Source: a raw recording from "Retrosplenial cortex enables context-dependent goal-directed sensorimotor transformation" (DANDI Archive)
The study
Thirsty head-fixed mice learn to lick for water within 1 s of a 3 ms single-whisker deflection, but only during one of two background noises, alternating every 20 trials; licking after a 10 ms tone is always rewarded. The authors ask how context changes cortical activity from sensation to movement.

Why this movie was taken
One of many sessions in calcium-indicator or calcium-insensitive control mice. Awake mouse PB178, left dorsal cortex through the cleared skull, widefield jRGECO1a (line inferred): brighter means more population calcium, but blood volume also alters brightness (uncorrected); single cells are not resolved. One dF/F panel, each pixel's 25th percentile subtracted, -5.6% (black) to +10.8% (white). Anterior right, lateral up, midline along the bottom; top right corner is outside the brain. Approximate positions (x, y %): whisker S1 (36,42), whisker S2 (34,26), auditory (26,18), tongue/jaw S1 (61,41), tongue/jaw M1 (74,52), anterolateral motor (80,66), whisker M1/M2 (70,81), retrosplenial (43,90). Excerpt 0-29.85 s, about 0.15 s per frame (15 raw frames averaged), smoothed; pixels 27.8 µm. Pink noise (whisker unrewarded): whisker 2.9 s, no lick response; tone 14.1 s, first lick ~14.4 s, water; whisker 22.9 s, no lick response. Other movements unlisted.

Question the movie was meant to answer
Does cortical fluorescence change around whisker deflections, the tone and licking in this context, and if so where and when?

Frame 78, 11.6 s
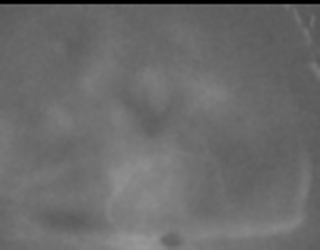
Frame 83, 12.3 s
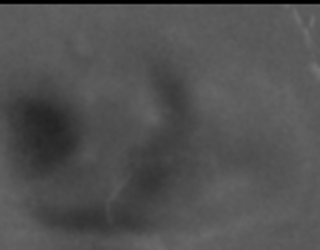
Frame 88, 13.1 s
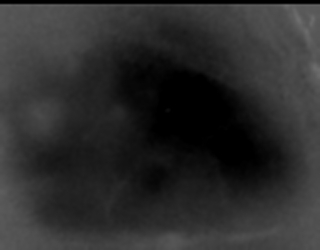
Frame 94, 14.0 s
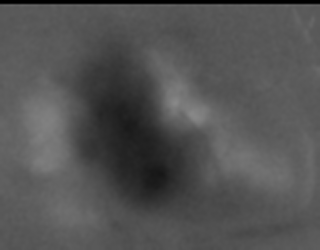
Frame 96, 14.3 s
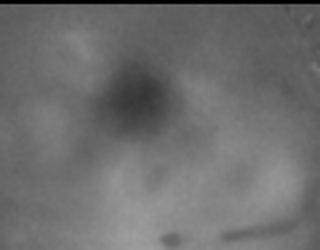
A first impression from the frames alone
The pre-tone pause travels: it starts as a thin crescent, fills orofacial cortex, then withdraws backward behind a bright front, and whisker S1 is the last large area to recover. Frames: at 12.3 s the trough is a narrow crescent from the anterior whisker S1 border toward limb cortex. At 13.1 s it is centred on tongue/jaw cortex. At 13.5 s it runs from whisker S1 into frontal cortex. By 14.0 s it lies over whisker S1 and limb/trunk cortex, with a bright band along its anterior edge, and at 14.3-14.4 s only a round trough at whisker S1 remains prominent. Established: slow down-up cycles in quiet wakefulness can travel across cortex. Inference: a spreading pause is followed by a rebound front that recruits orofacial and frontal neurons first, so the tone arrives when body maps are at different phases of recovery. Hyperaemia from the earlier limb burst fits poorly because the darkest tissue is orofacial rather than limb cortex.

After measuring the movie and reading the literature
Whisker cortex recovers late from one quiet pause
Just before a tone, much of the visible cortex of a waiting mouse dimmed for about 1.5 seconds and brightened again area by area, with the whisker area among the last, but this order was not general across mice and does not look like one travelling wave.

Cause is untested here: there was no behaviour video, spike recording, blood correction or full-rate data. What follows is about timing.

Mice in this task must withhold licking for 2-5 s before each trial. In this recording, after a limb-area burst fading by about 11.6 s, much of the left dorsal cortex dimmed until about the tone at 14.1 s. Does that dimming travel?

It is real and probably neuronal. It respects area borders. Tongue/jaw S1 changes by up to 7.3% in 0.3 s here, against at most 1.5% in the single calcium-insensitive movie, whose dimming around its tone and lick is smooth. Depth is uncertain because 5-16% of pixels reach the display floor in several frames.

The travelling story is only partly right. The crescent at 12.3 s exists, but visual cortex darkened earlier. Dark area then rises from 4% to 42% of the measured field in one 0.15 s frame, and the dark centroid barely moves from 12.45 to 13.8 s.

Recovery is ordered. Visual cortex leaves at 13.57 s, orofacial and anterolateral motor cortex at 13.81-13.86 s, limb at 14.07 s and whisker S1 at 14.21 s. Exit is flat over 2.5 mm, steps up in anterior whisker S1, then falls again toward visual cortex. Recovery closes in from two sides. Relative to each area's own rebound, limb, retrosplenial and whisker cortex tie.

The order is not general. Across 36 non-overlapping troughs in five calcium movies from three mice, whisker S1 left later in 14, earlier in 13 and together in 9. In the 2 s before stimuli the counts are 5, 6 and 4 of 15. In another mouse, whisker cortex brightens while orofacial cortex stays dark.

Evidence against my reading: in this mouse alone, whisker S1 was later in 7 of 11 and earlier in 1, frontal areas led it in whole-movie correlations, and two other thresholds lean toward later whisker recovery overall, 19 against 11 and 16 against 9. A mouse-specific tendency is possible, found after looking.

Frame averaging probably did not create the exit order: simulated waves of 5-40 mm/s kept their lag. Clipping affects depth more than exits at -1.5%. The excerpts were short and chosen by others, so frequencies cannot be generalised.

I conclude (about 70%) that this is one large instance of the local and multi-area fluctuations of quiet wakefulness; movement or lick preparation may contribute. The source paper analyses pre-stimulus windows by zero-lag correlation. Awake voltage imaging already reports mixed standing, local and travelling patterns. What is left as new is small: one pause's order, and a tendency in one mouse worth testing over whole sessions with face video.

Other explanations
1. One spreading trough with a backward rebound front. For: frames 93-96; exit later in whisker S1; the tendency within PB178. Against: visual exits first, flat frontal exit, stationary centroid, bright whisker S1 while orofacial cortex is dark at frame 171 and at frames 132-134 of rec_16214044, 8 of 15 earlier in PB185. About 15%.
2. Movement or lick preparation starts the orofacial/frontal rebound at ~13.8 s. For: medial and frontal areas join and a lick follows at ~14.4 s. Against: begins before the tone, visual first. Untested without video; about 25% as a contribution, overlapping with the main explanation.
3. Blood volume. For: no blood correction is described in the dF/F Methods, and tdTomato dims after its tone. Against: too fast, area-shaped and several times larger than tdTomato ROI steps of up to 1.9%. About 4% as main cause.
4. Motion, splice or display. Clipping exaggerates flat darkness; areas change independently while vessels keep their place by eye. About 1%.

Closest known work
Nearest: PMC10015011 (opened, keyword passages): mouse voltage imaging; awake cortex has many local sources, sinks and saddles plus plane and standing waves, broader directions, large waves 20-40 mm/s, local patterns near 3 mm/s. Same: mixed local and large patterns without one direction. Differs: voltage, no task. Left as new: only the area order of one pre-tone pause and a weak one-mouse tendency.
PMC5401891 (opened, keyword passages): slow-wave motifs somatosensory-to-visual and visual-to-motor, from anaesthesia to awakening; active waves.
PMC5648115 (opened, keyword passages): calcium delta activity runs front to back under ketamine/xylazine, altered when awake.
PMC6331430 (not opened, abstract only): slow large fluctuations in quiet awake rodents.
PMC13313688 (opened): source, zero-lag pre-stimulus correlations.

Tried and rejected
Plane fits to entry and exit times (R2 0.03-0.35). Lagged correlations: zero except tongue/jaw M1 and anterolateral motor leading in the main movie. First half-rise ordering dropped: arbitrary window. First count (14 later, 13 earlier, 10 same of 37) let neighbours share runs; replaced by 36 non-overlapping troughs.
Threshold matters: at 0.3/0.5/0.8 SD the counts later-earlier-same are 19-11-8, 14-13-9, 16-9-5, so loose and strict thresholds lean to whisker later (medians 0.07, 0.02, 0.08 s); pre-trial 7-4-3, 5-6-4, 5-6-2; troughs deeper than -3%: 3-1-1, 2-2-1, 2-2-1. tdTomato also yields 4-7 threshold-defined 'troughs' because thresholds scale with each trace, so the count alone does not prove neural origin. A check stopped with an error at the visual area after printing the others.
Averaging test: a noise-free simulated wave averaged in 0.15 s bins kept its exit lag to within about 5 ms for 5-40 mm/s; this assumes equal ramps at every place.

